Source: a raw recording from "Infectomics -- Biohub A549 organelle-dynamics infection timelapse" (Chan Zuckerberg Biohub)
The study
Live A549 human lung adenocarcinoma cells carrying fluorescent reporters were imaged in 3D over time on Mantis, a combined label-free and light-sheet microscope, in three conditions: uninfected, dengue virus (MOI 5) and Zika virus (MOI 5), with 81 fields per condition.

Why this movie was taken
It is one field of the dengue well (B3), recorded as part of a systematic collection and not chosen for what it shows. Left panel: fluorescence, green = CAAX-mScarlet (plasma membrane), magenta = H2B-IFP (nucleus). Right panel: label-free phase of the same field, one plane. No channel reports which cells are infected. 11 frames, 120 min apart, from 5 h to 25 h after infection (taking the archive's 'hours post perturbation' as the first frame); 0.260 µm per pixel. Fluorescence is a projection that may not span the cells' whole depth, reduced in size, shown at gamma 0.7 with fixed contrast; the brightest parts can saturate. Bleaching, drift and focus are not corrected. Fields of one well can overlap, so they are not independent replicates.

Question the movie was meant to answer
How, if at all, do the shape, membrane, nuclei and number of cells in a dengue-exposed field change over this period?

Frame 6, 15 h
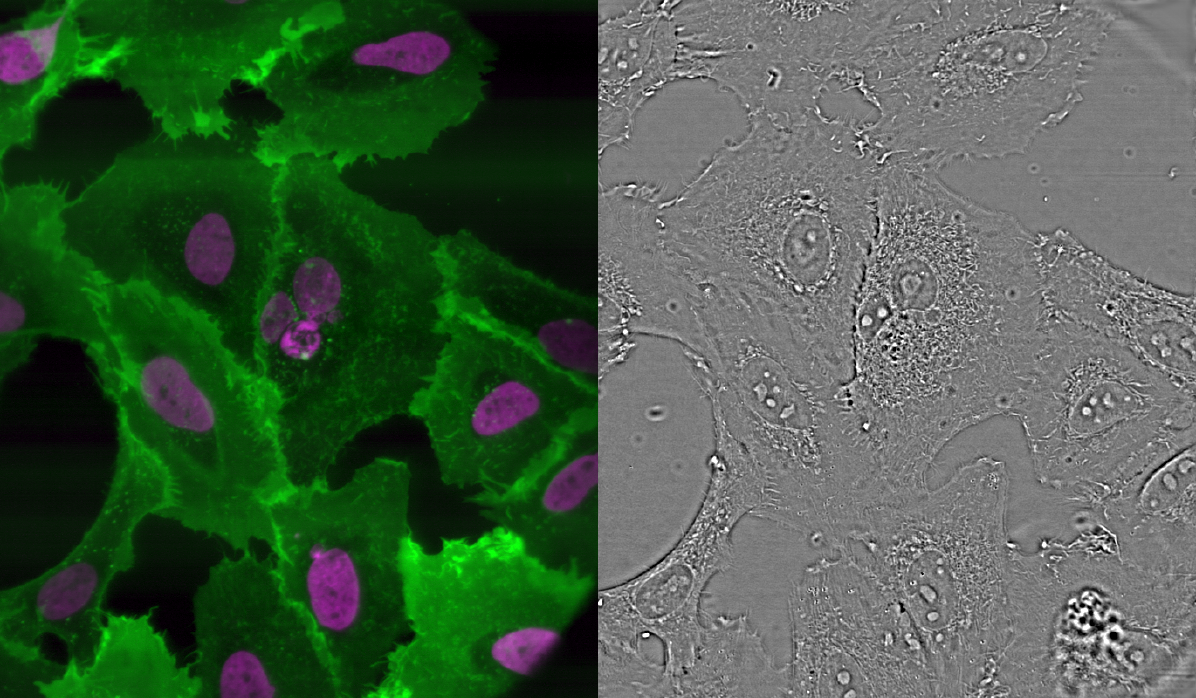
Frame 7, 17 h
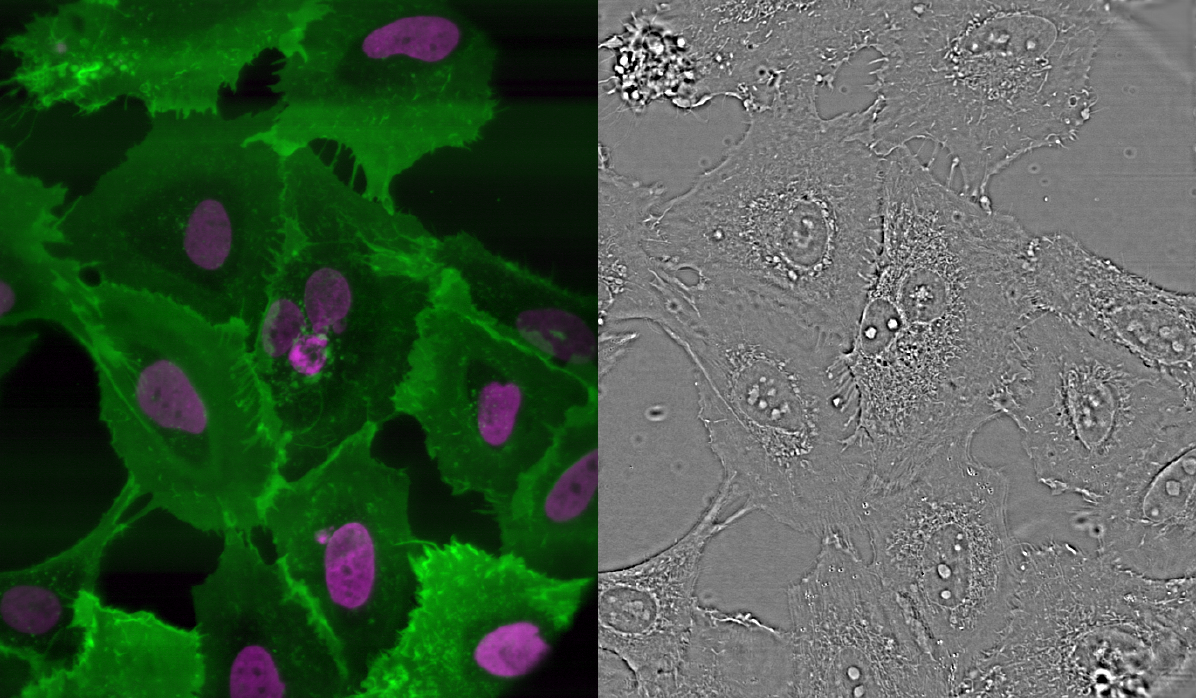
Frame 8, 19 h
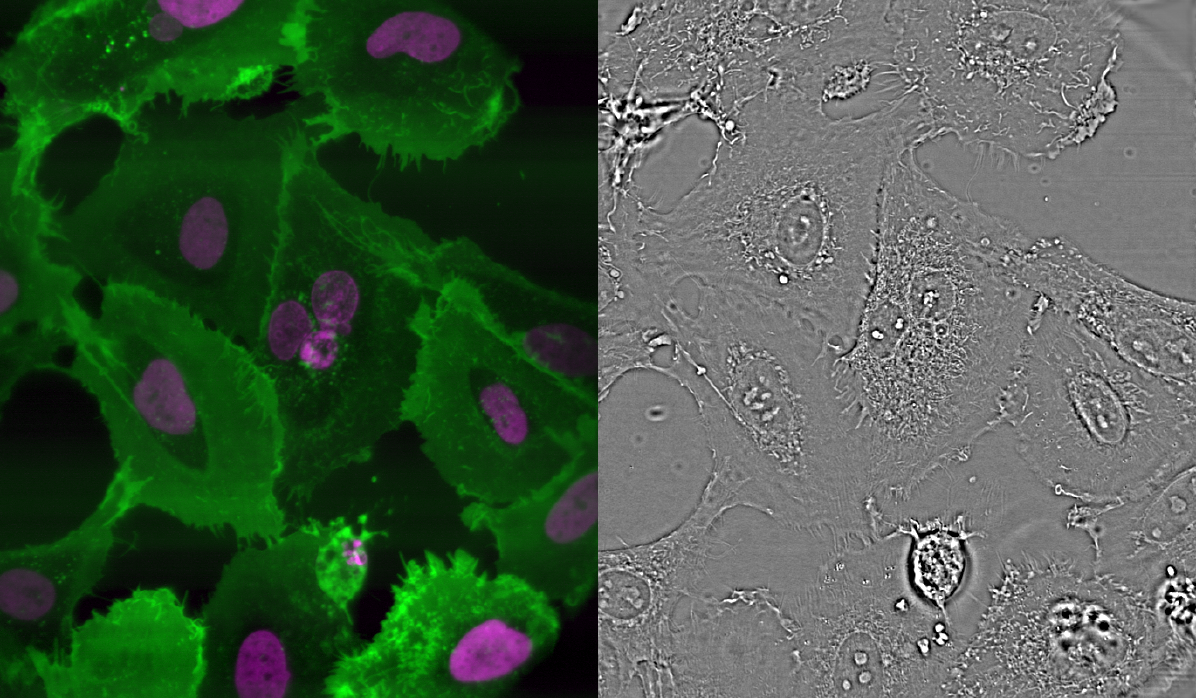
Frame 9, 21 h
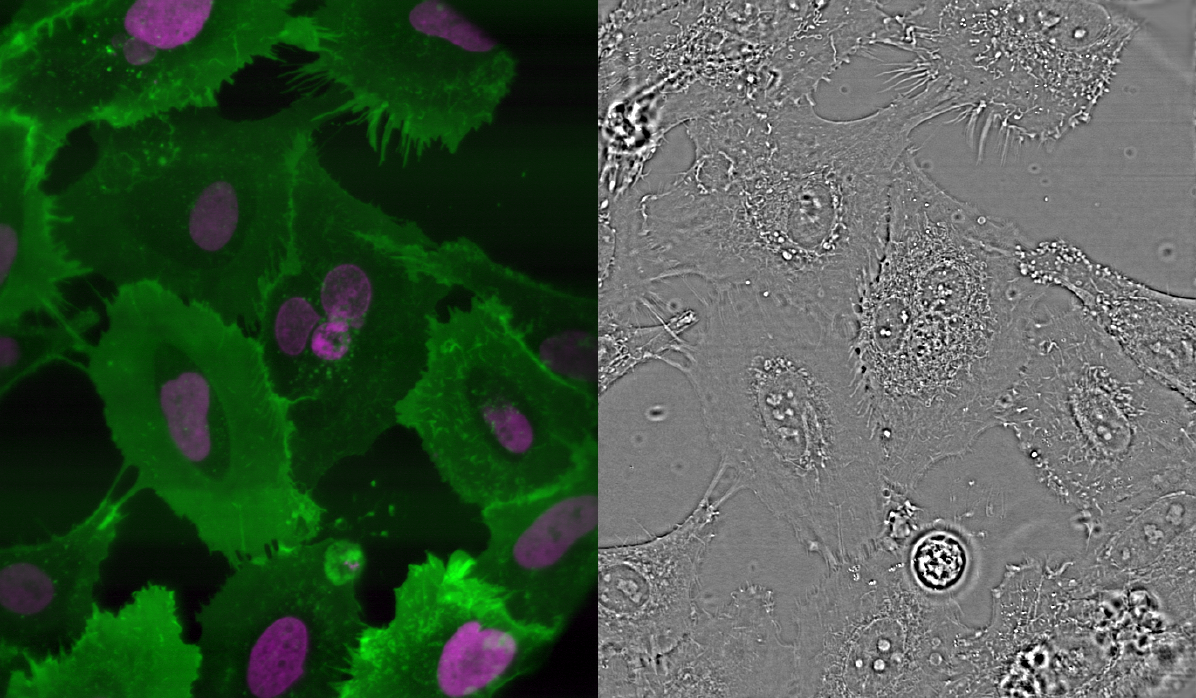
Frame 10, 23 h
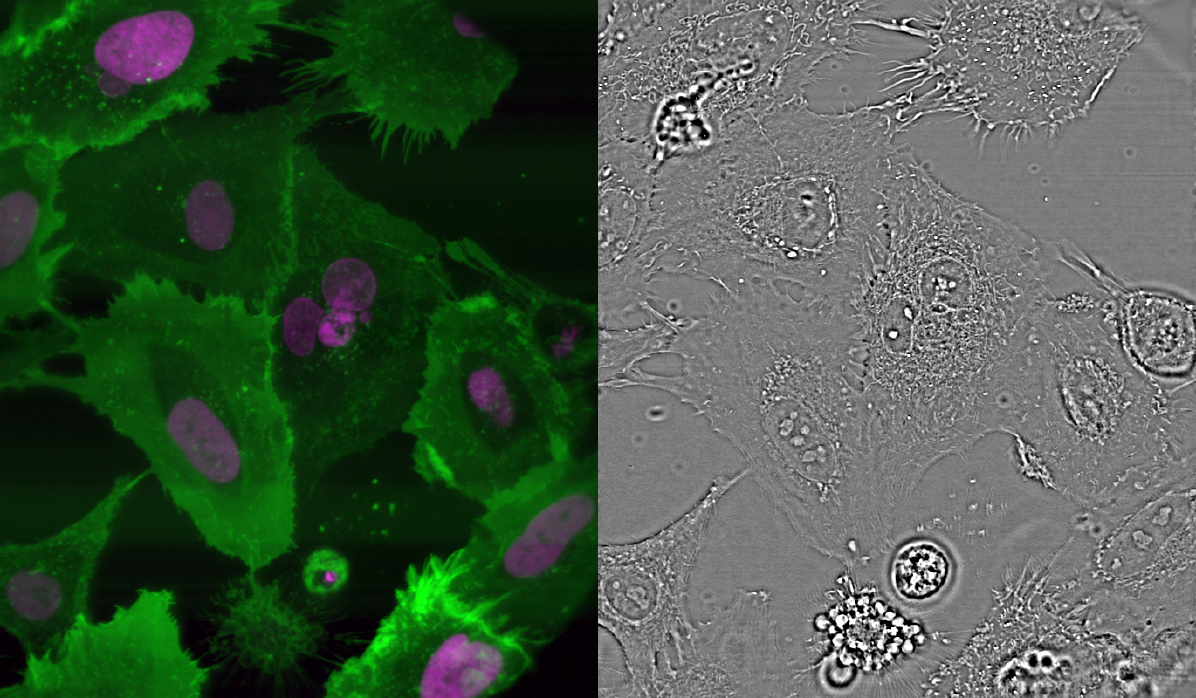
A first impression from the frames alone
Perinuclear granules precede abrupt clear vacuolation around an intact nucleus. Seen: a ring of phase granules encircles this nucleus from about 15–17 h and remains through 23 h. By 25 h large clear vacuoles surround a nucleus whose H2B stays smooth, and the vacuoles have no obvious CAAX outline. The granule ring suggests a slow build-up before a fast swelling step. Established: Zika causes massive ER-linked vacuolation in other work, and swollen endosomes or stress can also make vacuoles. Inference: swollen ER or endosomes in a dengue-exposed cell is possible, perhaps a route to death distinct from the shrinking deaths nearby. It occurs in one cell and one final frame.

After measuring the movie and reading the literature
Sudden clear vacuoles around one cell's nucleus
Within two hours, the area around the nucleus of one dengue-exposed lung cancer cell filled with a honeycomb of clear compartments while the nucleus stayed whole, but too few such cells were found to say that the virus caused it.

What could not be tested comes first. No channel marks virus, ER or endosomes, filming stops at the first vacuolated frame, and only six fields could be opened. The comparison that was possible does not show a virus effect: at 25 h one of 34 segmented nuclei in three dengue fields had this vacuolation against none of 50 in two uninfected fields, and adding a dengue cell from 21 h still gives p of about 0.16 (counts).

What is seen is clear. At 23 h this cell's nucleus and a juxtanuclear zone are bordered by a thin line of granules. At 25 h the same zone is surrounded by a honeycomb of dark-lumened compartments with bright septa. Dark and bright pixel fractions around the nucleus rise more than threefold while background noise is unchanged. The nucleus keeps its size and smooth H2B. The membrane reporter gains no outline compared with 23 h. The phase image is a single plane, so projection did not create the pattern; the fluorescence projection could, however, hide a thin rim.

The proposed slow build-up is not supported. Granules are present from 5 h, and counts rise only modestly from 13 to 21 h, then fall at 23 h. They come earlier in time but are not shown to be a precursor.

It is not wholly unique. In dengue field 003002 an edge-cut cell has clear vacuoles at 21 h, and debris with a round body lies there at 23 h; the corpse was not tracked to that cell. In the single Zika field two, perhaps three, cells have larger vacuoles at 25 h, with a neighbour pressing on some. Shuffled patches scored by shape put 0 clear cases in uninfected fields, but I had already seen most movies, and the automatic texture score reached higher values in uninfected cells than in this cell.

ER swelling in an infected cell is the leading explanation because it matches Zika work, but at about 45% it is an inference. Non-viral stress and swollen endosomes remain open. Whether this cell dies is unknown.

The record reports nothing on this and has no paper. The nearest paper I opened, review PMC6971992, describes Zika-induced ER-derived vacuoles with paraptosis-like death from time-lapse and EM; dengue ER expansion has been filmed live (PMC9640912). What remains new is narrow: a rapid, label-free view of such a change in one dengue-exposed A549 cell, with one partial repeat.

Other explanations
Non-viral stress, osmotic or light damage, about 28%. For: only one well per condition, no significant excess over uninfected, dengue fields sparser than uninfected ones. Against: 0 of 50 uninfected nuclei at 25 h. Not excluded.
Swollen endosomes, macropinosomes or lysosomes, viral or not, about 22%. For: clear lumens of mixed size; drug-induced macropinosome vacuoles known in A549 (PMC9267113 abstract). Against: no CAAX rim, but that is weak because the projection can blur a rim and mature endosomes may lose the reporter. Not excluded.
Gaps below a lifting cell, or a neighbour moving over it, about 5% for this cell. For: the large compartments look as flat as medium; in the Zika field a bright neighbour presses on the vacuolated cell, so those cells are less clean. Against: no bright neighbour overlies this cell; fine septa ring the nucleus.
Focus, display or splice artefact, under 1%: neighbouring cells are sharp and continuous, noise unchanged. The phase is a single plane, not a projection, so projection or averaging cannot have made the honeycomb; a one-plane view can hide vacuoles at other depths in this and other cells, including controls.

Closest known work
Nearest opened: PMC6971992 (passages), a review: time-lapse and EM of Zika-infected cells showed extensive ER-derived vacuoles ending in paraptosis-like death. Same: large clear vacuoles after flavivirus exposure. Differs: Zika, origin and infection established. It cites Monel et al. 2017 EMBO J for this, which I could not open (PMC5470047 tried).
PMC9555206 (opened, passages): Zika vacuoles in neural progenitors, and HeLa, fibroblasts and astrocytes in the cited earlier work. Differs: virus, cells, timing (increase at 72 h).
PMC9640912 (opened, one passage): live single-cell ER expansion in dengue infection. Same: dengue and ER live. Differs: no passage came back for vacuol-, swell-, dilat- or A549.
PMC8121593 (abstract, not opened): dengue exposure vacuolates monocytic phagocytes in whole blood. Differs: cell type, TNF-linked.
PMC7508361 (abstract, not opened): Zika in muscle cells with caspase-independent effect. PMC7697661 (abstract, not opened): Zika vacuoles in neural progenitors by EM. PMC9267113 (abstract, not opened): macropinosome vacuoles in drug-treated A549.
Left as new: only the 2 h timing in label-free phase, in 1 dengue-exposed A549 cell (a second, edge-cut cell in another field).

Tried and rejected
Results against the reading: (1) texture score as vacuole detector: uninfected granular or rounded cells reach 12.0, above this cell's 9.5; counts above 6 at 25 h were dengue 5 of 34, uninfected 5 of 50, Zika 8 of 14. (2) Granule build-up: no sustained rise. (3) Weak septa-CAAX correlation exists at both 23 and 25 h, so some shared texture is present. (4) Through-hole test is weak, boxes not clean. (5) Uninfected patches 2 and 11 show one ring-shaped body beside a nucleus, not scored as septate vacuoles.
Dropped: low reporter as a mark of vacuolating cells, since ranks are not extreme and are confounded by bleaching and edges. Not counted: an edge-cut honeycomb patch in 003002 at 25 h, and slit- or dome-like Zika structures in patches 9, 12 and 30.

